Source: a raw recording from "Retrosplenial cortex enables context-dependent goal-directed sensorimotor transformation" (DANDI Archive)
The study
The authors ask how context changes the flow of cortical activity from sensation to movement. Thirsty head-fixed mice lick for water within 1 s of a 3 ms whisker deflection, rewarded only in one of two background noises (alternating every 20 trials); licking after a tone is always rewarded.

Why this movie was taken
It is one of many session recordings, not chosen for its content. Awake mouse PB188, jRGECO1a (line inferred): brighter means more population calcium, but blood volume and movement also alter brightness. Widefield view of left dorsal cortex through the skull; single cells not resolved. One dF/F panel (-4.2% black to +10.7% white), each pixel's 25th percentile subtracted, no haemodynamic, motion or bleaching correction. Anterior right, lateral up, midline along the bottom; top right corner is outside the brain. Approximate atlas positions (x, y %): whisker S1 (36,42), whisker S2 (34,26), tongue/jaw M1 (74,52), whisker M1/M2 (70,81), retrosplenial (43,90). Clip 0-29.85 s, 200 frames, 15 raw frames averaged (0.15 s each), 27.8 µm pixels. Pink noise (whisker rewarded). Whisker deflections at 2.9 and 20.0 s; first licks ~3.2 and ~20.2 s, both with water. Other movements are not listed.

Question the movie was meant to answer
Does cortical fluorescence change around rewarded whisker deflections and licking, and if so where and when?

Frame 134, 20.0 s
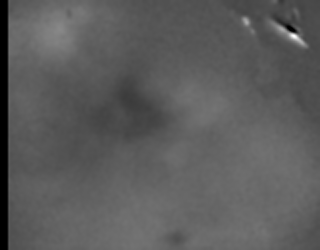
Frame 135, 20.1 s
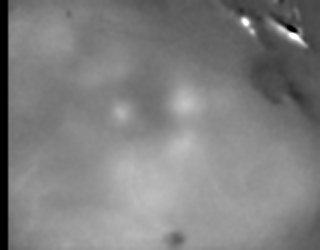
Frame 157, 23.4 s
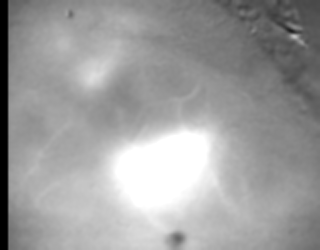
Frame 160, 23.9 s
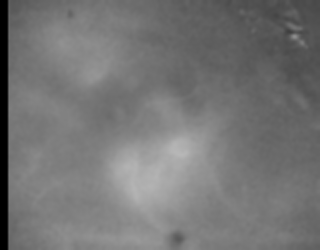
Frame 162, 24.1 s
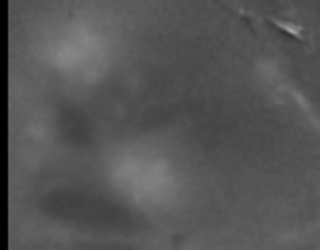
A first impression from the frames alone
Outsized limb/trunk event well after the second reward, with a displacement signature unlike other surges. Seen: from about 22 s limb/trunk cortex is strongly raised while mouth and frontal cortex are near baseline. It exceeds the +10.7% display limit around 23.4 s and is nearly off by 24.1 s. The dark anterolateral area that accompanies most other surges is absent or weak, while vessel outlines are sharp. Inference: this is a different behaviour (push, struggle, hindlimb movement), or, less likely, abnormal synchrony, rather than a larger version of the lick surge. Motion alone would be expected to affect cortex less selectively.

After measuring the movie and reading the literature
A body-movement-like burst in limb cortex after licking
About two seconds after a rewarded lick, one mouse's limb and trunk cortex brightened strongly for about two seconds while its mouth cortex was at first near rest, and similar bursts in two other mice suggest an ordinary body movement that nobody listed.

What cannot be tested comes first: no body video, LFP, raw frames for registration or haemodynamic reference was available. That a limb moved is inference.

What is seen: after the second reward, mouth cortex falls from 7% to about 1% by 22.2 s while hindlimb/trunk cortex holds about 6%. From 23.1 s limb cortex climbs again with forelimb, passing the 10.7% ceiling at 23.4-23.55 s and nearly ending by 24.15 s. The peak is roughly 11-12% by extrapolation. Mouth and frontal areas are quiet only in the first phase, reaching 4-5% at the peak.

The displacement claim largely holds. The brain-edge pattern repeats between lick surges (r 0.89-0.98) but matches this event only at about 0.45. It begins in the same frame as the limb step, though it also appears briefly before some lick surges. Anterior vessels are stronger here than in lick surges; posterior ones are not. Something moved differently from licking.

It is not unique. One event per mouse appears in 3 of 3 calcium mice (3 of 5 calcium movies, 0 of 1 control), by criteria set after viewing. Support is uneven. PB174's event is as large, but starts with an unrewarded lick, with mouth cortex at 3.4-5.5%. PB176's has quiet mouth cortex but peaks at only 5.8%, below its lick surges. Hindlimb leads forelimb in 2 of 3. The displacement signature could be tested in only 1 of 3.

In the tdTomato mouse, hindlimb signal above surround never exceeds 0.37%, against 4.54% here. But the midline ROI of that control reaches about 4%, and the clip has no licking or known comparable movement. It argues against a pure artefact at the hindlimb site only.

The S2 patch also accompanies lick surges, with similar slope on hindlimb cortex, so it does not mark this event.

The best account, about 75%, is ordinary uninstructed body movement. A larger lick surge does not fit the quiet mouth cortex of the first phase. Motion and blood volume contribute, but hardly explain an area-shaped rise in three mice. Epileptiform events as published are brief and recurrent; without LFP they are not excluded. Averaging, smoothing and baseline subtraction could not create the time course; clipping hides the top.

The source paper, in the passages read, has no such event and films the face. The nearest paper opened, PMC8285666, already reports limb/trunk rises in hit trials and discusses uninstructed movement. What remains is a single-event example: between-trial bursts can outsize the lick response in this preparation. A useful caution, not a discovery.

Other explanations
(a) Larger lick surge, about 6%. Against: mouth 0.6-1.4% with hindlimb about 6%; different corner pattern. For: lick surges share the S2 patch and limb bias, and mouth/ALM rise to 4-5% at the peak.
(b) Motion/focus making the whole peak, about 5%. For: displacement tracks the peak frame by frame and anterior vessels are strongest here. Against: area-shaped 6-12% rise in three mice; lick surges have larger corner displacement (rms 0.82 v 0.43) with a smaller limb peak; control hindlimb selectivity <=0.37% with corner rms up to 0.34 and r -0.24 between them. The control clip has no licks and no proven comparable movement.
(c) Blood volume as main cause, about 4%. For: no correction; a vessel changes from dark (148-151) to bright (153 on). Against: steps within 0.15-0.3 s and fall within about 0.6 s.
(d) Abnormal synchrony, about 4%. Against: about 2 s, two steps, no repeat in 30 s, tracks displacement; published events are brief, stereotyped, 0.1-0.5 Hz. For: above 10% dF/F, also a published mark of such events. No LFP.
(e) Body touch or passive slip without self-movement, about 6%; not separable here.

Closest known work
Nearest: PMC8285666 (opened, passages; widefield RCaMP, whisker-lick task): same - limb/trunk areas rise in hit trials, and uninstructed movement is raised as a broad cause; differs - trial averages, delay before the lick. Left as new: single, separate limb/trunk bursts exceeding the lick response in 2 of 3 mice.
PMC10097678 (opened, passages): same - forelimb displacement drives forelimb S1 and M1 in widefield calcium; differs - passive.
PMC12871110 (opened, passages): same - somatosensory-motor motifs with spontaneous forepaw movement; differs - mutant study, haemodynamic correction, paws filmed.
PMC6814845 (opened, passages): same - hindlimb/forelimb responses starting in S1; differs - electrical stimulation, voltage dye.
PMC10120783 (opened, passages): same - widefield activity in locomotion; differs - treadmill.
PMC5604087 (opened, passages): same - events above 10% dF/F; differs - brief, recurrent, GCaMP6 lines.
Musall 2019: recalled and cited, not found or opened.

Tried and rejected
Limb-plus-lick regression gives high limb weights in the two other PB188 clips, but with r2 0.28-0.54 and negative lick weight; not counted. PB174 frames 153-155 and 185-186 pass the map and hindlimb criteria but not hindlimb minus mouth >=4%; not counted. My first-draft claim that sharp vessels are not special was too strong: true for posterior, not anterior vessels. Its posterior match r 0.83-0.88 was inflated by self-inclusion; leave-one-out is 0.36-0.65. Whole-frame high-pass components mix cortex with displacement. Corner tests in PB174/PB176 uninformative.
Processing: 15-frame averaging and 0.8 px smoothing can blur but not create a 2 s regional event. The percentile subtraction is a fixed offset per pixel. Dividing by F0 could exaggerate dim areas, but not the time course. Clipping hides the true peak. The 30 s excerpt cannot give a rate.

